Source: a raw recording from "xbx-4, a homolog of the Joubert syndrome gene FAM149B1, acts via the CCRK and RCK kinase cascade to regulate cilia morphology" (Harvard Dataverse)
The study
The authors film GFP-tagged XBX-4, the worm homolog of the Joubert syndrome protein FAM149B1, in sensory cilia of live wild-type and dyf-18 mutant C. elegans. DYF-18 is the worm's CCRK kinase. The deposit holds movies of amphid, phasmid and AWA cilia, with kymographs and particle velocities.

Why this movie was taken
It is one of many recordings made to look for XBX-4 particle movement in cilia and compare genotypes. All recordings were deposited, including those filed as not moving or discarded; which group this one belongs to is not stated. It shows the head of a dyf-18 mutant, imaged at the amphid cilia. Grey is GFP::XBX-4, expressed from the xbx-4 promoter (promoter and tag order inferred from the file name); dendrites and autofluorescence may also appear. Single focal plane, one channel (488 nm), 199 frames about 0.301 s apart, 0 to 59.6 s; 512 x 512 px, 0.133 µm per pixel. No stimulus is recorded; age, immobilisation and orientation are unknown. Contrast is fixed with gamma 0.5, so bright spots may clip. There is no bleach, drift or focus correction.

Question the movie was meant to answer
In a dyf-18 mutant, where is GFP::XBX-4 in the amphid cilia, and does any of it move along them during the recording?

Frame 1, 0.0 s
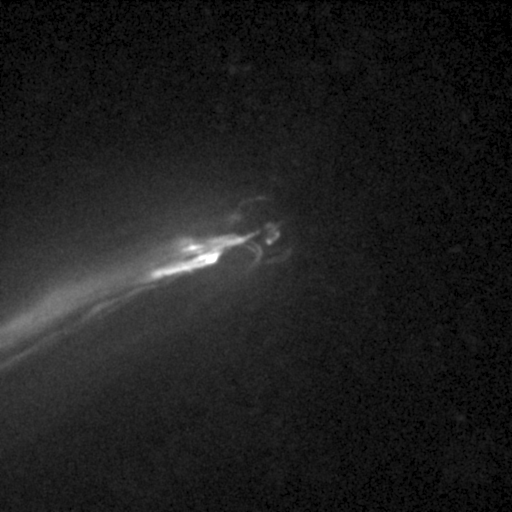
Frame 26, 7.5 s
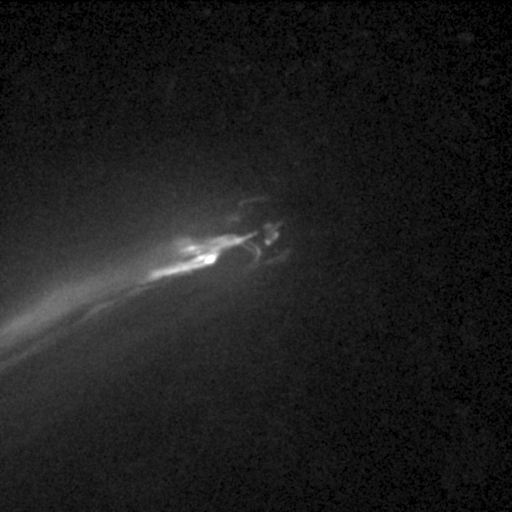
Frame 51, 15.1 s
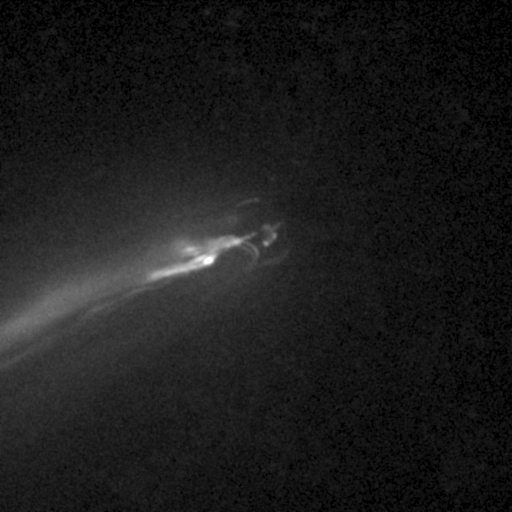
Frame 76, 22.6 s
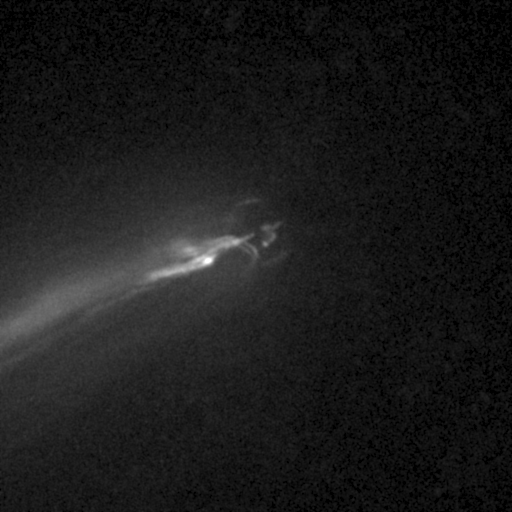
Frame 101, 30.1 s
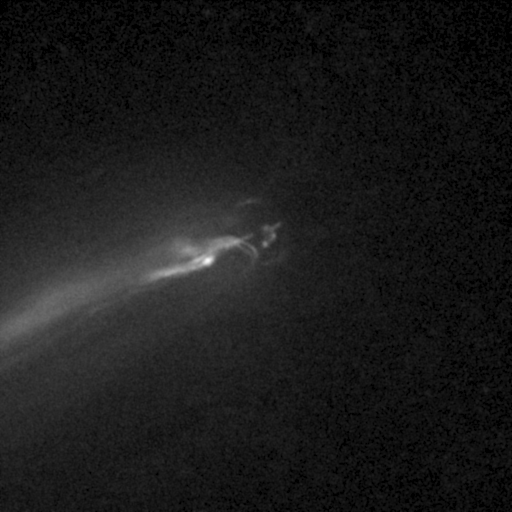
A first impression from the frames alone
A small fraction of GFP::XBX-4 still moves noseward at IFT-like speed without DYF-18. The notes record two convincing faint passages, at about 13-15 s and 18-21 s, at roughly 1 µm/s. Bundle fluctuations also shift noseward across the recording, while tissue beside the endings shows no such shift. These speeds lie between the known middle-segment (about 0.7 µm/s) and OSM-3-alone (about 1.2 µm/s) rates. By inference, some XBX-4 rides kinesin-driven trains and this loading does not strictly need DYF-18. The passages are only slightly brighter than the pool, and overlapping cilia could mix several tracks.

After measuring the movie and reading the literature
Cilium protein still travels tipward in one mutant
In one of three filmed worms carrying a mutation in the kinase gene dyf-18, faint packets of the tagged cilium protein XBX-4 drift toward the cilium tips at about the usual speed of ciliary cargo trains, a kind of movement the authors' data record says they measured.

XBX-4, the worm homolog of the Joubert syndrome protein FAM149B1, works with the kinase DYF-18 (CCRK) in shaping sensory cilia. Does GFP::XBX-4 still travel along amphid cilia in a dyf-18 mutant?

What these movies cannot test comes first. There is no IFT marker, the allele is not named, and only 1 of 3 mutant animals shows clear movement.

In that animal the movement is real as a collective signal. Along the upper ciliary bundle, fluctuations carry about 2.2 times more power toward the nose than away, matched by 0 of 300 direction-free surrogates; dendrite, streak and off-cilium lines do not show this. Registration and line width do not change it, and it fades as the line slides off the bundle. Drift is slow. Planted tracks of 4-8% contrast give an effect of this size.

The two passages are the best noseward streaks on the line, at 13.8 and 19.0 s. Taken singly they are not proof: three control-line streaks also exceed their surrogate maxima, one of them off the cilium and moving in reverse. Other measurements also speak against the reading. A first asymmetry score was not significant (p 0.2); a longer line through the bright patch leaned the other way; frames 76-103 show no bias. The line was chosen after a first look.

The best reply is movie 109. The same line, moved by the image offset, gives z 7.5. But 109 is the same worm (r = 0.994), so it argues against chance and says nothing about other animals. Mutants 101 and 106 are negative or unclear, and neither is a good view. Wild-type 130 has a weak signal on one of four lines; 133 is marginal. Control lines there reach z of 3 or more, so neither is secure and genotypes cannot be compared.

The correlation peaks near 0.7 µm/s, slower than the reader's 1 µm/s, and equal to established middle-segment IFT. Carriage on anterograde trains is therefore the likeliest cause, but it is inferred; another carrier of similar speed remains possible. "Small fraction" was not measured.

The deposit's record describes kymographs and particle velocities of XBX-4 movement in wild type and dyf-18 mutants, so the authors studied this themselves; the paper could not be opened. The nearest paper opened shows a few LF4A kinase particles riding IFT in Tetrahymena, and Chlamydomonas CDKL5 keeps riding IFT without the CCRK homolog. The finding is probably true of this animal, expected, and not new.

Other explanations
1. Drift or bending of the worm (about 5%). Against: same with and without registration; at most 0.08 px per frame; confined to the bundle (109 sweep). For: one 109 off-cilium line had z 3.3 at low correlation 0.04, and a wild-type dendrite line reached z -3.7 after registration (0.9 raw), so z near 3 is not proof.
2. Noise plus choice of line (about 5%). For: the line was chosen after looking; single streaks as strong occur on control lines. Against: 0 of 300 surrogates, and z 7.5 in 109 on the same line, fixed by offset.
3. Vesicle or membrane movement, or another carrier, at similar speed (about 10-15%). Not separable without a second colour.
4. Residual DYF-18 activity. Not testable; leaves the movement real but removes the claim that DYF-18 is not needed.

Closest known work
Nearest opened: PMC6682161 (passages read). Tetrahymena LF4A-GFP, a kinase of the RCK family, is mostly immobile in cilia with a few particles moving at IFT speed. Same: mostly static signal, few movers at IFT speed. Differs: protein and organism; no test of its movement after CCRK loss in the passages read.
PMC12711092 (passages read): Chlamydomonas CDKL5 rides IFT and its transport stays elevated without LF2, the CCRK homolog. Same logic, different cargo and organism.
PMC8692433 (Maurya and Sengupta 2021; tried, could not be opened; record read): same protein, mutant and cilia, with velocities.
PMC9391949 (passages read): says XBX-4 regulates DYF-18; no XBX-4 movement in passages read. PMC13126320 (passages read): xbx-4 behaviour. PMC12237634 (passages read): review of kinases and IFT turnaround. PMC12086560: not available. PMC11043347: reader returned an unrelated paper, not used.
Left as new: nothing beyond an independent quantification of one animal, as far as the record shows.

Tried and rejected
Mean asymmetry score with block-shift null: not significant on the upper line (p 0.2); replaced by a band-limited power ratio with symmetrised phase-random surrogates, a change made after that result. Streak counting is weak: 097 upper 8 noseward, 3 reverse, surrogate mean 3.9, maximum 6; 109 upper 6 and 1, maximum 6, so not above chance there. Treating 109 as an independent mutant: rejected, same worm. Genotype comparison of amount or speed: not attempted, since there are two wild-type movies in other orientations and brightness is not comparable.
Processing as a cause: movie smoothing (0.8 px), line averaging, gamma and detrending are the same for bundle and control lines and have no preferred direction; surrogates keep the same spectrum. It is one focal plane, not a projection, but overlapping cilia blend. Clipped pixels were 95 at most in the frames sampled, and no duplicate frames were found. The first reader's choice of 44-70 favours the stronger half; the second half is weaker but still biased.

